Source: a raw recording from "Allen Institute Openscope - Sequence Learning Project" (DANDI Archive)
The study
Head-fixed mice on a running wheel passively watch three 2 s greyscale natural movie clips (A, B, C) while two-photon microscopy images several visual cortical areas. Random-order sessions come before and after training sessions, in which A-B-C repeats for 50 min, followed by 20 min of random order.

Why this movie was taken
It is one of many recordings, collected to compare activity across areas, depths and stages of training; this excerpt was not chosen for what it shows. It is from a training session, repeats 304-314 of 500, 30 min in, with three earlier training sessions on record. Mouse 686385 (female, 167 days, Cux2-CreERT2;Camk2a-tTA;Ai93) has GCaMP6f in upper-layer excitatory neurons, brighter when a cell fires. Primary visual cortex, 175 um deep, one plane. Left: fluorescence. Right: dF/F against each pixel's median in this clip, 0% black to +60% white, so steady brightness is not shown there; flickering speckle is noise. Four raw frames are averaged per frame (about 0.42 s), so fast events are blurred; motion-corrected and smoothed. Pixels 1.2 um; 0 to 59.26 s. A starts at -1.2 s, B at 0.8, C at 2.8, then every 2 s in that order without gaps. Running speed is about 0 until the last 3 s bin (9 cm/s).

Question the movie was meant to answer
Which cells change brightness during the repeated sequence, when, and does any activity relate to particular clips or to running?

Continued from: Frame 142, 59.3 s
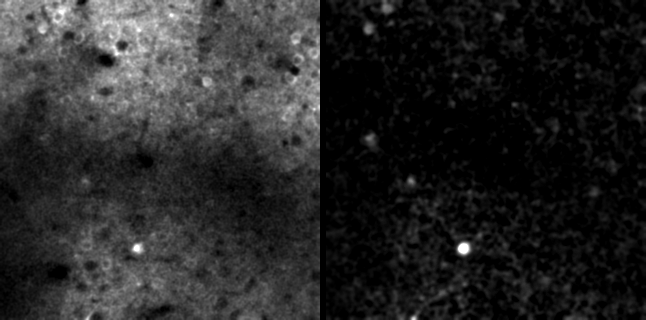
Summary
Layer 2/3 pyramidal neurons in V1 fire in sparse sets that follow one another through each 6 s A-B-C cycle. Spikes admit calcium, GCaMP6f brightens, and the signal usually fades within about a second as calcium is cleared.

The order repeats. A neighbouring pair fires as C gives way to A, followed by a dim-band soma, a lower-edge cell and a triangular soma early in A. A round soma touching the triangular one fires late in A and in mid-B, a small dendrite-like spot late in B, and a compact soma late in C. The compact soma fired in all ten C clips, the lower-edge cell early in nine of ten A clips, the spot late in nine of ten B clips, and the round soma in seven of ten late-A and seven of ten mid-B periods. Single responses varied in size and some were skipped.

The whole field also brightens by a few percent in mid-B, and often late in C, and dips late in A. This is probably neuropil activity following the clips; tissue structure stayed stable at most of these times, except for a small shift at 34.9 to 36.6 s.

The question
Many active cells relate to particular clips. Of 70 bright spots, 19 repeated at the same phase more than expected by chance (p of 0.01 or less), where about one would be expected. Averaged over the spots, repeatability appeared at 6 s but not at the other periods tested from 4 to 8 s.

Fixed order alone cannot separate clip drive from anticipation, but a recording of apparently the same field, before any training and with clips in random order, helps. There the compact soma fired in all five C clips, the lower-edge cell in eight of nine A clips and the spot in eight of nine B clips, with little elsewhere. The stronger pair member fired as C ended in four of five C clips, three times when a grey screen followed. Features of the clip just seen therefore explain most of the locking, without learning or prediction of the next clip.

Running is not answered: the one late bout brought no clear surge, and most cells active during it had fired at that phase at rest.

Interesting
1. Two touching somata beside the dark gap differ in timing: the triangular one fires about 0.6 to 1 s into A, the round one late in A and in mid-B. Neighbours can therefore prefer different features of one clip. In the random-order recording the round soma also fired in one B that followed grey (40.3 s there), so its B response does not need A first. Confidence is fairly high for two cells; imaging at higher resolution would settle it.

2. The compact lower-tissue soma fired at the C-to-A change in exactly the seven cycles when the stronger pair member fired strongly, and in none of the three when it did not (40.8, 47, 53.0 s). They may share an input that sometimes fails, perhaps with eye position or brain state. The lower soma showed no response in the random-order recording, which could mean that it needs training or the C-A order, or merely that the plane differed slightly. Confidence is low; imaging it through training with eye tracking would test this.

3. The spot with a thin process flared late in B at one fixed place, so it is probably one dendrite with clip-specific input. Imaging dendrite and soma together in sparsely labelled cells could separate local input from back-propagating spikes.

